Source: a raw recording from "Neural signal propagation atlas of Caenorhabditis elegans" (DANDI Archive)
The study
The authors activate single head neurons of immobilized, awake C. elegans with a cell-sized two-photon spot, usually about every 30 s, while imaging calcium across the head, to map how activity propagates between neurons and compare this with the anatomical wiring.

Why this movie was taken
It is one excerpt from a large collection of such recordings, not chosen for what it shows. Worm 53 is a young adult, wild-type background (AML462), expressing nuclear GCaMP6s (brighter = more calcium) and the light-activated actuator GUR-3/PRDX-2 throughout its neurons. Left: fluorescence; small spots are neuronal nuclei. Right: dF/F against the first 7 s, orange up, blue down, saturating at ±83%, each frame averaged with the one before. A ring marks the laser's aim from 3 s before each pulse and is red during it: AVER at 7.3-7.8 s (55% from left, 62% from top of each panel), AVEL at 41.9-42.4 s (50%, 60%). There are 119 frames, 2 per second, 0-58.99 s; each is a maximum projection of about 25 planes, so depth is lost. Motion and bleaching are uncorrected; movement gives paired orange and blue edges, and a flash only during a pulse can be laser artefact. Scale is not recorded; the view may be rotated or mirrored.

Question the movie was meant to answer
Does calcium change in the targeted neuron or in other head neurons around each pulse, and if so where, when and in which direction?

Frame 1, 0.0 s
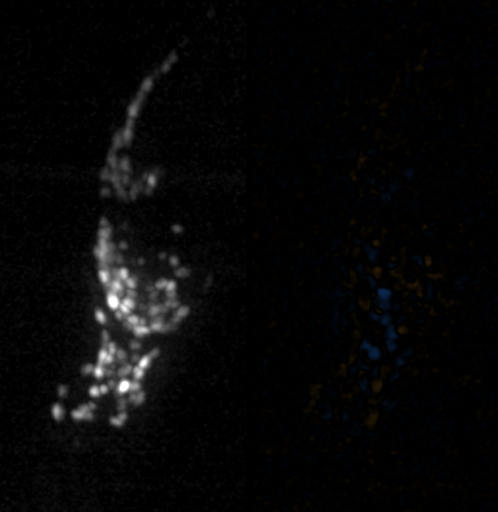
The system is the awake brain of a young adult worm held still, whose small, mapped set of head neurons normally integrates sensory input and selects movements. Sensory neurons and interneurons exchange signals in the nerve ring, through chemical synapses, gap junctions and extrasynaptic neuropeptides. GCaMP6s in the nuclei makes each cell body a bright spot. The dim, tapering file of nuclei is probably the ventral nerve cord, with the retrovesicular ganglion as the small group at its head end, so the nose lies at the opposite end. The front group is then the anterior ganglion, and the narrow gap between it and the large middle group probably marks the nerve ring, which has anterior and lateral ganglia on either side (PMC11238089). The AVE targets lie at the front edge of the middle group, just behind that gap.

In other work, AVE is a command interneuron that promotes backward movement, drives anterior A-type motor neurons and shares gap junctions with RIM, RMD and RME (PMC2694797 for the gap junctions). The laser will activate GUR-3/PRDX-2, a hydrogen-peroxide-sensitive system that depolarizes the cell, testing whether AVE's excitation reaches its partners.

No pulse has been given, and no targeting ring is present. The nuclei differ widely in baseline brightness, reflecting both expression and calcium. Several nuclei in the middle group and one patch in the front group lie modestly below their mean for the first 7 s while a few others lie above it; one frame cannot separate calcium from focus, so it does not yet show whether the network is active.

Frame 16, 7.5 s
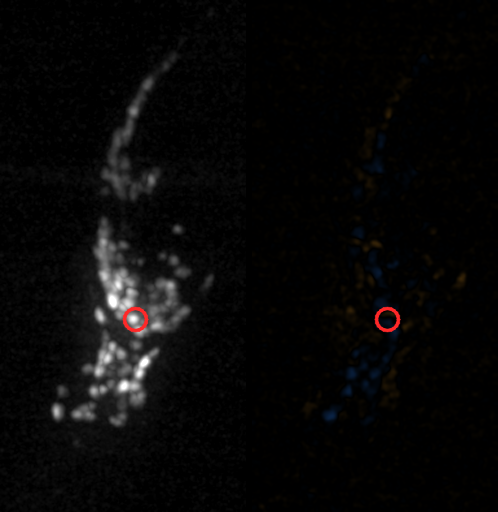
AVER is now receiving its pulse, about 0.2 s in, but its calcium has not risen beyond the frame-to-frame flicker it already showed. Its nucleus shows only a faint paired bright and dim edge, as a slight shift would give. This does not yet mean stimulation failed: GUR-3/PRDX-2 must depolarize the cell and open calcium channels, the calcium must reach the nucleus, and GCaMP6s must respond, while this frame's dF/F is averaged with one from before the pulse.

No other neuron shows a convincing response. Nuclei in the group ahead of AVER dim together beside a brighter strip along one flank, while nuclei farther back show mixed edges. That is more likely a small head movement, perhaps including depth, than inhibition spreading from AVER.

The network was not fully steady before the pulse. Many nuclei flickered up and down together, which fits movement or focus, but one nucleus behind AVER grew brighter over these seconds and one just ahead of AVER dimmed to roughly half its early peak. Those slower drifts could be spontaneous calcium or depth change, so a later rise must stand out from a moving baseline.

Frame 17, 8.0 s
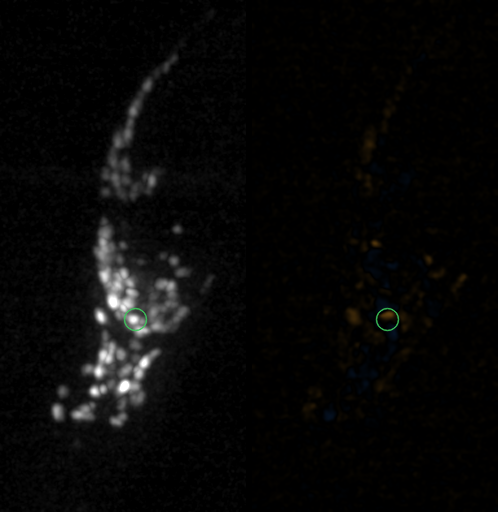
AVER may now be starting to respond: about 0.7 s after pulse onset, with the laser off, the positive signal on the rear side of its nucleus has strengthened while the negative edge ahead of it has shrunk. A pure shift would tend to deepen both edges, so some calcium entry is plausible, probably through voltage-gated channels opened by GUR-3/PRDX-2 depolarization. The rise is still no larger than this nucleus's earlier flicker, however, and movement could explain part of it.

Two dimmer nuclei beside AVER, on the side away from the ventral-cord flank, are also slightly above their earlier range: a small one inside the laser's ring by about 20% and one just outside it by about a third. These are early, small changes, but they sit where direct activation would be expected. A separate nucleus on the ventral-cord flank, level with AVER, has brightened across most of its body; its faint increase was already present during the pulse, and its brightness was jumping by similar amounts before it.

The dimming in the group ahead of AVER is already fading, which supports movement over inhibition. No broad network response is visible yet.

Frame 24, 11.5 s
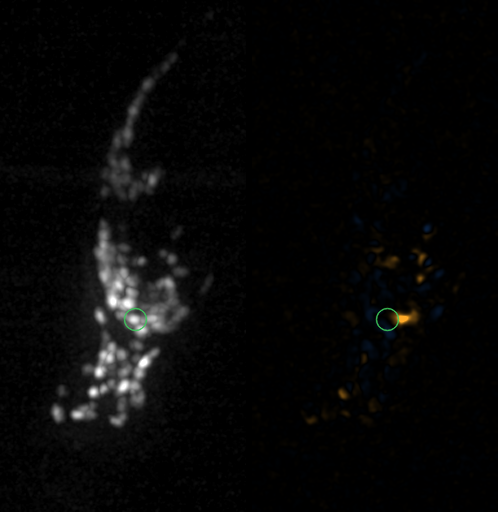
A neuron immediately beside AVER has become strongly active, the first large calcium rise after the pulse. Its signal was faintly raised from the pulse onward, climbs steeply between 9.5 and 11 s, and reaches nearly three times its starting brightness by 11.5 s without a comparably strong dim edge, so movement alone is a poor explanation. A smaller nucleus inside the laser's ring, between AVER's bright nucleus and this neighbour, has also risen by about 40% since 8.5 s. AVER's own bright nucleus lit up across its body at 8.5 s, then returned to its usual flicker; other nuclei flickered up in that same frame, so its response remains doubtful.

The delayed, sustained climb probably reflects continuing calcium entry plus slow nuclear reporting. In other recordings of this dataset, directly targeted neurons also take several seconds to climb, so the lag does not by itself mean a relay. AVER could have recruited this neighbour through synapses, gap junctions or peptides, the laser may have caught it directly, or the rise may be spontaneous; its identity is unknown.

The candidate on the ventral-cord flank has not grown and is now faint, which weakens it as a follower. Mixed edges among the scattered nuclei fit further head movement, not broad recruitment.

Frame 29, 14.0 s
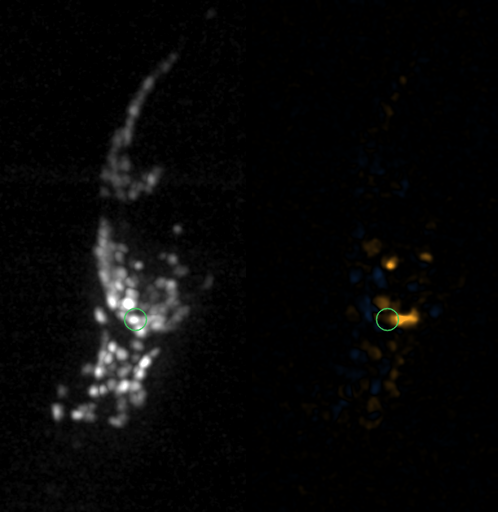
The neurons beside AVER are holding high calcium, but no longer in step. The brightest one, just outside the laser's ring, reached about three times its starting level near 12.5 s and has levelled off or begun to ease by 14.0 s, almost 7 s after pulse onset. The outer end of the signal, farther from AVER, is still climbing and has just passed twice its starting level, and the small nucleus inside the ring has also kept rising. The broadening streak therefore probably contains two or more nuclei rather than one cell still filling with calcium. Persistence through the head's small shifts argues for sustained depolarization, not a brief spike.

A small nucleus farther back in the middle group is now a second candidate. It was diffusely positive at 11.5 s and has sharpened into a compact, brighter core, with a dimmer nucleus beside it also up, so both rise later than AVER's neighbour. This order fits relayed or slow peptide signalling, but also spontaneous activity.

The nucleus just behind AVER brightens mainly in the latest frame, too briefly to judge. AVER's own bright nucleus alternates dim and bright between frames without a sustained rise, so movement or focus explains it better than calcium.

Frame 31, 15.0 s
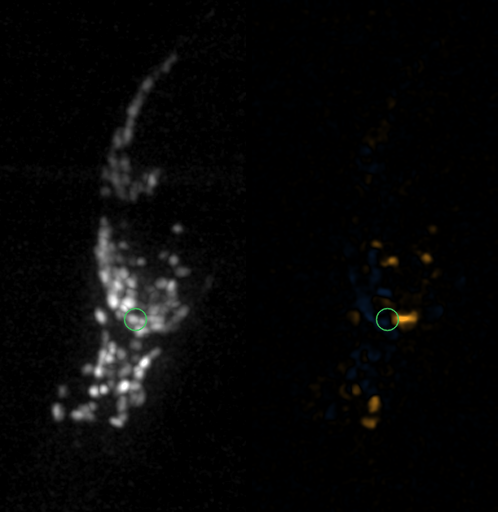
The brightest neuron beside AVER is now losing calcium, almost 8 s after pulse onset: it remains about twice its starting level, but has given up roughly 40% of its rise since its peak near 12.5 s. Clearance probably already exceeds entry as its depolarization wanes. The outer end of the streak also steps down, while the small nucleus inside the laser's ring stays well above its starting level.

The small nucleus farther back in the middle group has lost its compact bright core within 1 s. Because nuclear GCaMP6s usually falls more slowly, focus or movement probably contributed to that peak, so any relay order drawn from it is weak. The nucleus just behind AVER now has a dim edge, and AVER itself has dipped again, so neither shows a sustained calcium rise.

Two nuclei at the nose end of the front group brighten over this second, while nuclei behind them dim. That opposing pattern fits tissue shifting in depth, although late recruitment or spontaneous activity remains possible if their rise persists.

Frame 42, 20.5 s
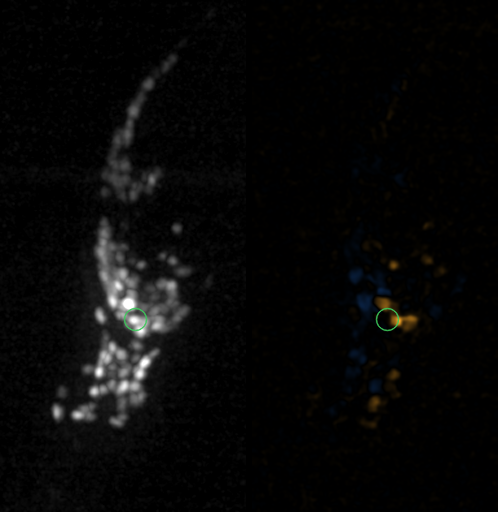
The neurons beside AVER now separate clearly by their kinetics. The one just outside the laser's ring has halved its rise by about 16.5 s and is only about 60% above its starting level by 20.5 s, 13 s after pulse onset, so clearance exceeds entry there. The small nucleus inside the ring, by contrast, is still near its highest level, about 80% above its start, after a slow climb that began about a second after the pulse. It lies off the aim's centre but within its ring, so it is the best candidate here for direct activation, whether or not it is AVER; the bright nucleus nearest the aim's centre stays near baseline.

The nucleus just behind AVER has a better case than before. It stays positive from 16 s despite flicker and holds the brightest level in raw fluorescence, which fits a late calcium rise; its delay allows relayed or spontaneous activity.

The small neuron farther back remains weakly positive. The pair at the nose end of the front group persists but fades, still compatible with a depth shift. Two bright nuclei on the ventral-cord flank have meanwhile been dimming smoothly since about 10-12 s, which could be falling calcium or slow drift.

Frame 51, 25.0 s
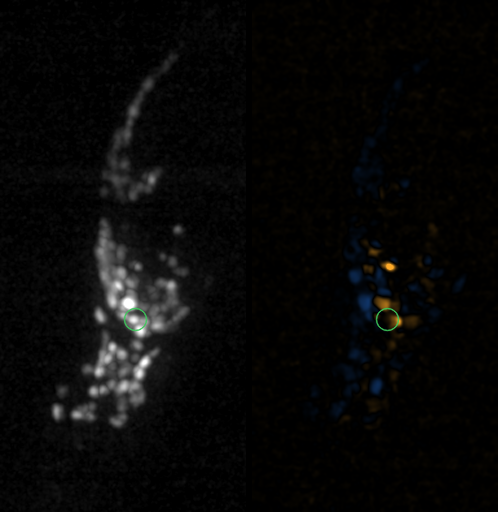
The response beside AVER is winding down at two speeds. The neuron just outside the laser's ring is close to its starting level by 25.0 s, nearly 18 s after pulse onset, while the small nucleus inside the ring peaked near 21 s and still stays clearly raised. This supports two nuclei with different calcium kinetics, one lasting far longer than the other, and not a displaced edge of AVER's bright nucleus. The nucleus just behind AVER also remains positive and bright in raw fluorescence, which favours a sustained calcium rise, although the dim area bordering it keeps some displacement possible.

The small neuron farther back is now the brightest positive cell. It fades at 22.0 and 24.0 s and returns between, faster than nuclear GCaMP6s would normally clear, so movement or focus probably drives the flicker. Its peaks have nevertheless grown, which leaves room for a late calcium rise, relayed or spontaneous.

The pair at the nose end of the front group has largely faded while nearby nuclei stay dim, giving no support for lasting recruitment there. Two nuclei on the ventral-cord flank have now lost roughly a quarter of their signal in a smooth decline. Neighbours hold steady, so bleaching alone is a poor explanation; lower activity or drift fits better, and inhibition is not established.

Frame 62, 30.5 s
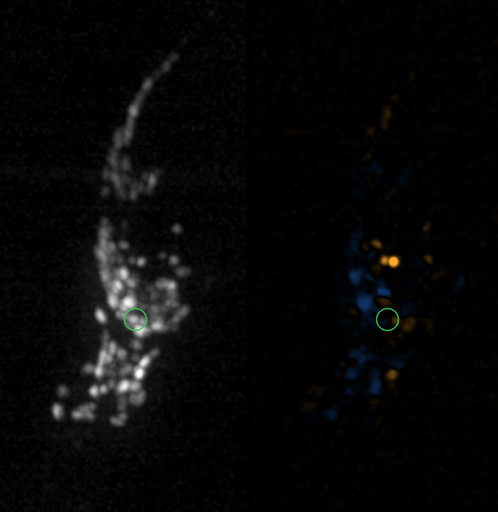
A small neuron farther back in the middle group is now holding high calcium, about 23 s after AVER's pulse. Its signal steps up near 26 s, stays strong through this interval without the deep dips seen earlier and with no matching dim edge, and the nucleus stands out in raw fluorescence. A true late rise fits best. A second positive nucleus separates beside it from 26 s and climbs with it, perhaps a co-active or electrically coupled partner. So long a delay fits slow peptide signalling or spontaneous activity better than direct fast transmission.

Near AVER, activity is ebbing: the small nucleus inside the ring has lost half its rise, the neuron just outside is almost back to baseline, and the nucleus just behind AVER falls to a thin positive band by 30.5 s. AVER's bright nucleus remains near baseline. What weak signal remains beside the ring now sits a little closer to the nerve ring than the original response did, so it may come from another nucleus.

One nucleus in the front group becomes moderately positive, but adjacent dim nuclei leave a depth shift possible.

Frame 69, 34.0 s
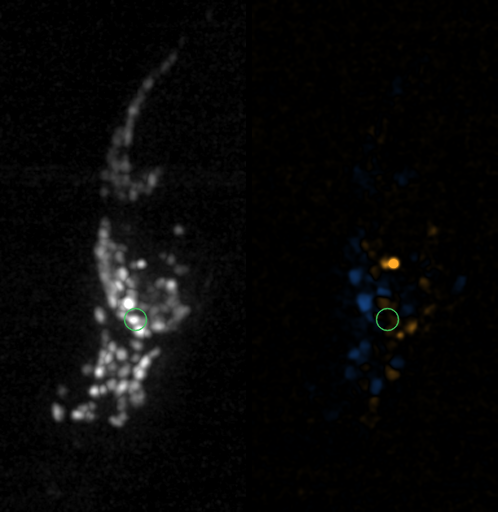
The small neuron farther back is sustaining its activity, almost 27 s after AVER's pulse and with no new stimulation. It remains the strongest calcium increase in the head apart from a brief dip near 32 s, when many nuclei shift together, so movement rather than repolarization probably caused the dip. A plateau this long fits persistent depolarization, whether spontaneous or maintained by slow modulators. Its companion's signal flickers but stays raised.

A different nucleus on AVER's side of the group begins to gain signal from 32.5 s, with a second small positive spot beside it. It lies about one nucleus-width nearer the nerve ring than the neuron that responded after the pulse, which is back at its starting level, so this is probably a new, spontaneous rise and not renewed entry in the first cell. AVER and the nucleus just behind it look suddenly brighter together in raw fluorescence at 34.0 s, yet AVER's dF/F is only faintly positive. A focus change is more likely than synchronous firing.

The dim nuclei along the ventral-cord flank are largely unchanged, while several nuclei at the rear of the front group have started to dim since about 29 s. Neither shows inhibition from a known source.

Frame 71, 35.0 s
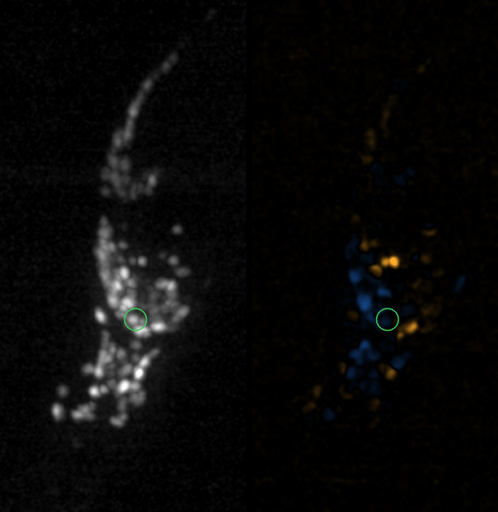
A second neuron near AVER, closer to the nerve ring than the one that answered the pulse, is probably taking up calcium. Its signal strengthens to 35.0 s, and its nucleus is brighter and more compact in raw fluorescence, while AVER and the nucleus just behind it dim. Nearly 28 s after AVER's pulse and before AVEL's, this looks more like spontaneous activity or slow modulation than an evoked response; the head is shifting and the rise is only about 2 s old.

AVER and the nucleus behind it lose their joint brightness within half a second, and AVER's dF/F turns slightly negative. That is too fast for nuclear GCaMP6s decay, supporting a focus change at 34.0 s.

The small neuron farther back stays strongly active. Its companion now resolves as a separate nucleus, so displacement of one cell does not explain the pair, but coupling remains a guess. Several nuclei at the rear of the front group continue the steady dimming that began near 29 s. The decline is smoother than the head's frame-to-frame shifts, so lowered calcium is as plausible as a slow change in depth, but nothing identifies inhibition.

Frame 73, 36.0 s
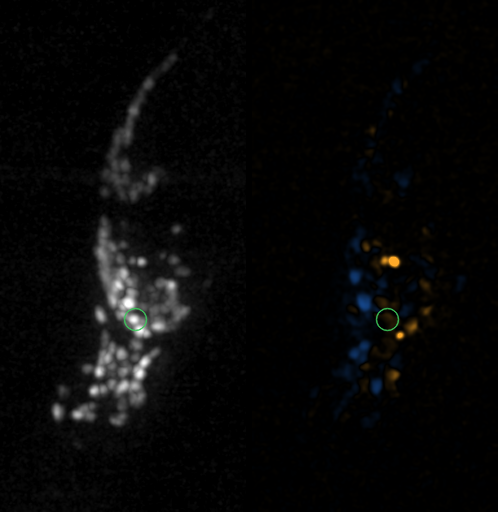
The small neuron farther back is sustaining its high calcium. Its core is strong at 35.5 and 36.0 s, almost 29 s after AVER's pulse, and it also brightens in raw fluorescence. Its plateau is now hard to attribute to movement, although the half-second step probably is partly a focus change. Its companion weakens slightly and does not follow it, which gives no support for coupling.

The newly active nucleus near AVER, on the nerve-ring side of the first responder, loses some signal and compactness within a second, too fast for nuclear GCaMP6s clearance. Part of its peak at 35.0 s was therefore probably focus, though it remains well above its level before 32 s. A small adjoining nucleus, closer to AVER, instead sharpens into a bright spot over both frames. This could be a real rise, but AVER and the nucleus just behind it regain their raw brightness with it, repeating the state seen at 34.0 s. AVER's dF/F is only faintly positive, so shared refocusing fits better than joint firing.

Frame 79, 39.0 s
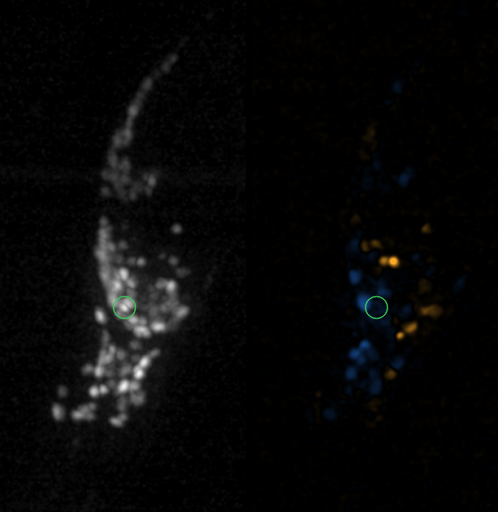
The head network is entering AVEL's pre-pulse period already active, so a rise after the coming pulse must be judged against ongoing calcium signals. The aim has moved to AVEL and falls on two closely apposed nuclei, one of them the cell just behind AVER, so that cell may be AVEL; its earlier positive signal is gone by 39.0 s, and its raw brightness has fallen along with AVER's, as a focus change would do. The bright nucleus bordering the aim on the ventral-cord side has lost about half its starting brightness in a long, smooth decline, so it too enters this period far from its baseline.

The small neuron farther back still holds high calcium, about 32 s after AVER's pulse. Near AVER, both the late-rising nucleus and the small adjoining spot remain positive for 3 s even as AVER returns to baseline, which supports real calcium there; their alternating strength still shows some movement.

A nucleus on the flank opposite the ventral cord has gained a modest, lasting signal since about 33 s, broader from 36.5 s, possibly spontaneous. Nuclei at the rear of the front group stay dim, which does not establish inhibition.

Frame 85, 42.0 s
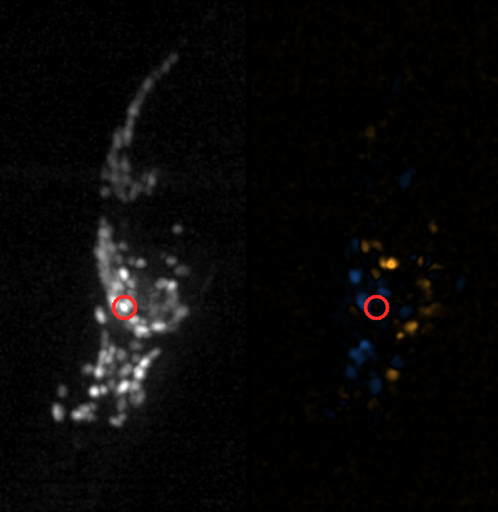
AVEL is only about 0.1 s into its pulse, and the fluorescence at the aim has already changed. The nucleus at the centre of the ring flashes about 50% brighter than over the previous 2 s. That is too fast for GUR-3/PRDX-2, calcium entry and nuclear GCaMP6s, and several other targets in this dataset flash in the same way during their pulse, so laser light is the likeliest cause. The nucleus bordering the ring on the ventral-cord side, which had been dimming for half a minute, steps up by about 30% in the same frame. Whether that is light, focus or calcium depends on whether it outlasts the pulse.

The pulse arrives in a network with ongoing activity. The small neuron farther back has held high calcium throughout, now almost 35 s after AVER's pulse, and the late-rising nucleus and adjoining spot near AVER also stay positive, which strengthens the case for sustained activity there. The nucleus on the flank opposite the ventral cord also keeps its modest raw brightness.

Several nuclei at the rear of the front group stay dim throughout; slow drift or lowered calcium remain possible, but AVEL cannot be the cause.

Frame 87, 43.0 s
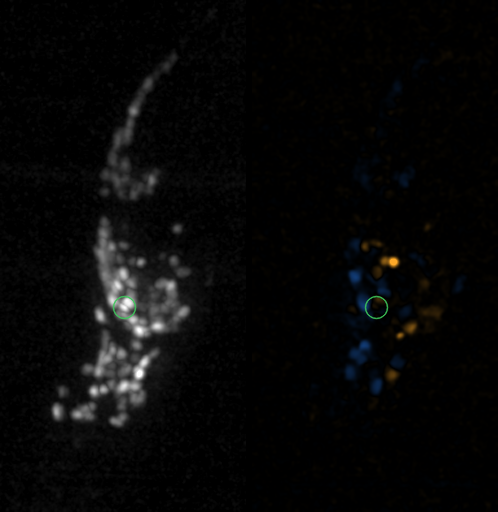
A neuron bordering AVEL's aim is holding a sudden gain in signal, the clearest change locked to this pulse. The nucleus on the ventral-cord side of the ring stepped up by about 30% in the pulse frame and keeps that level at 43.0 s, about 1.1 s after onset, with the laser off and no comparable step among other nuclei. Direct activation by spillover of the laser is plausible; a step this quick is unusual for nuclear GCaMP6s, so a lasting effect of the light on fluorescence or a local shift cannot be excluded.

AVEL itself is uncertain. The nucleus at the aim's centre fades from its pulse flash over about a second, and the apposed nucleus shows a faint positive rim. Part of this outlasts the laser, so brief calcium entry is possible, but the changes are close to the earlier flicker, and either of the two nuclei could be the target.

No distant follower has clearly joined. The small neuron farther back was already strongly active, and the late-rising nucleus and spot near AVER simply persist, so none of these can be credited to AVEL. The dim nuclei at the rear of the front group are largely unchanged.

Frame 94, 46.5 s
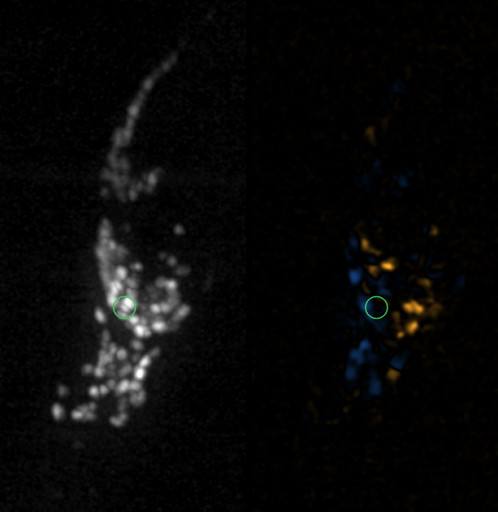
Two adjoining neurons level with AVEL, between it and the flank opposite the ventral cord, now show the clearest calcium climb after this pulse. The outer one rises first, from about 44 s, and has doubled by 46.5 s; the inner one, which had been sliding below its baseline, turns up at 45.0 s, about 3 s after pulse onset, and is already the brighter by 46.5 s. Gradual climbs fit calcium entry with slow nuclear reporting. Synaptic, electrical or peptide signalling from the stimulated cell could drive them, but so could spontaneous activity, and a lag of 2-3 s does not by itself prove a relay because directly targeted neurons also report slowly.

The nucleus bordering AVEL's ring keeps the step it gained at the pulse, while the nuclei at the aim's centre return to their usual flicker, so AVEL's own activation is not confirmed.

The late-rising nucleus near AVER also strengthens. A bright nucleus behind AVEL edges up at 46.5 s. Striped edges among flank nuclei farther back from 45.0 s show tissue displacement, which may inflate some changes. The small neuron farther back smears and weakens at 46.5 s, more likely through movement than rapid repolarization. The front group shows no new sign of inhibition.

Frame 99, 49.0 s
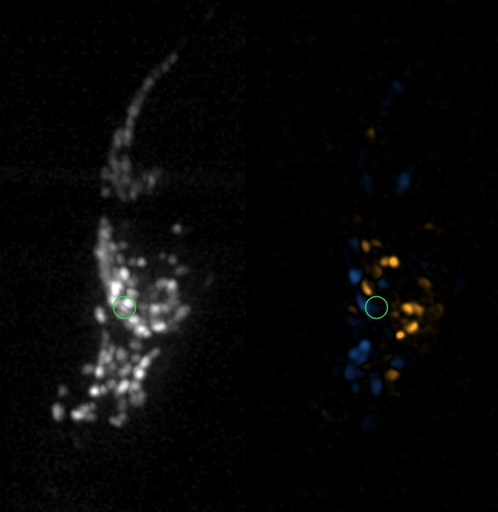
Calcium is still spreading to new cells 5-7 s after AVEL's pulse. A bright nucleus about two nuclear widths behind AVEL climbs steadily from 46.5 s and is well over half again as bright by 48.5 s, in raw fluorescence as well as dF/F. The smooth, one-directional climb is a poor match for movement; the dim strip beside it comes mainly from neighbours whose signal had fallen much earlier. It is a second candidate follower, though it may be spontaneous.

The inner neuron level with AVEL is holding its calcium high. Its signal survives after the striped edges among the flank nuclei fade by 47.5 s, so tissue displacement did not create this rise. The outer one peaks near 47 s and begins to ease, so two nuclei with different kinetics contribute. The nucleus bordering AVEL's ring also keeps its gain, while the aim's centre stays near or slightly below baseline.

The small spot near AVER brightens into a compact core by 49.0 s, probably adding calcium to activity that preceded this pulse, while the late-rising nucleus beside it stays strong. The small neuron farther back is compact and bright again by 47.5 s, confirming that its earlier smear was movement; its companion persists beside it. The dimming at the rear of the front group largely persists.

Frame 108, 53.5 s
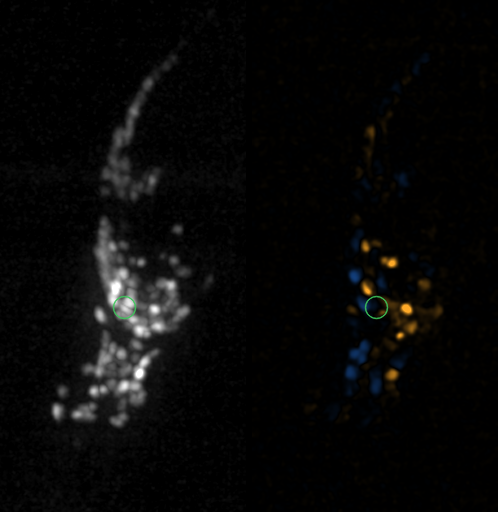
Two neurons that rose after AVEL's pulse sustain their activity almost 12 s after its onset. The inner neuron level with AVEL tightens into the brightest core in the region and stands out in raw fluorescence, while its outer neighbour falls back through 49-51.5 s and does not return; the two nuclei have different calcium kinetics, the inner one probably still depolarized. The bright nucleus behind AVEL also holds its full gain, so a calcium rise explains it better than displacement. AVEL itself remains near baseline apart from a faint rim, so whether it drives either neuron is unresolved.

Near AVER, the late-rising nucleus and the small spot both weaken after about 52 s, consistent with calcium clearance beginning to exceed entry. Weak signal in the area between AVEL and the active neuron flickers but is slowly strengthening, so some further recruitment there is possible.

The small neuron farther back stays high. One front-group nucleus remains moderately positive among persistently dim neighbours, with no new evidence of inhibition.

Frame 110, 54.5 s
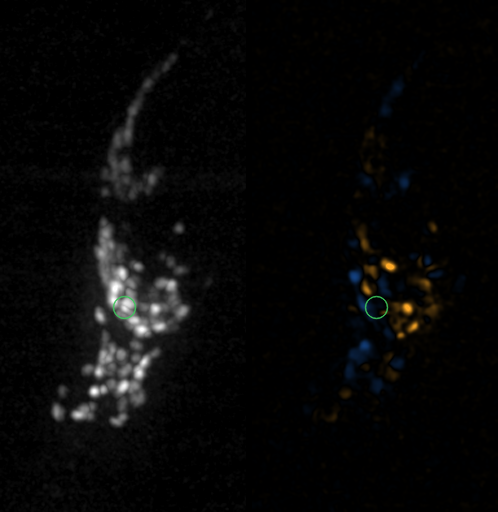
The head is probably moving slightly again, so most of this second's changes say little about calcium. At 54.5 s, paired bright and dim edges appear among flank nuclei farther back. The small neuron in the rear of the middle group and its companion blur into one elongated signal, and the front-group nucleus that had been positive for some time drops to a weak, edged patch within half a second. Nuclear GCaMP6s would not normally clear that fast, so displacement or defocus is more likely than repolarization.

The inner neuron level with AVEL stays strongly positive through this shift, over 12 s after pulse onset, which supports sustained depolarization, although its core is slightly smaller. The bright nucleus behind AVEL holds its gain as well. AVEL itself remains at or just below baseline, so its activation is still unconfirmed.

Near AVER, the late-rising nucleus sharpens in outline while the small spot dulls. The nucleus's overall brightness does not recover, so the sharper shape is a focus effect on top of the calcium clearance already under way.

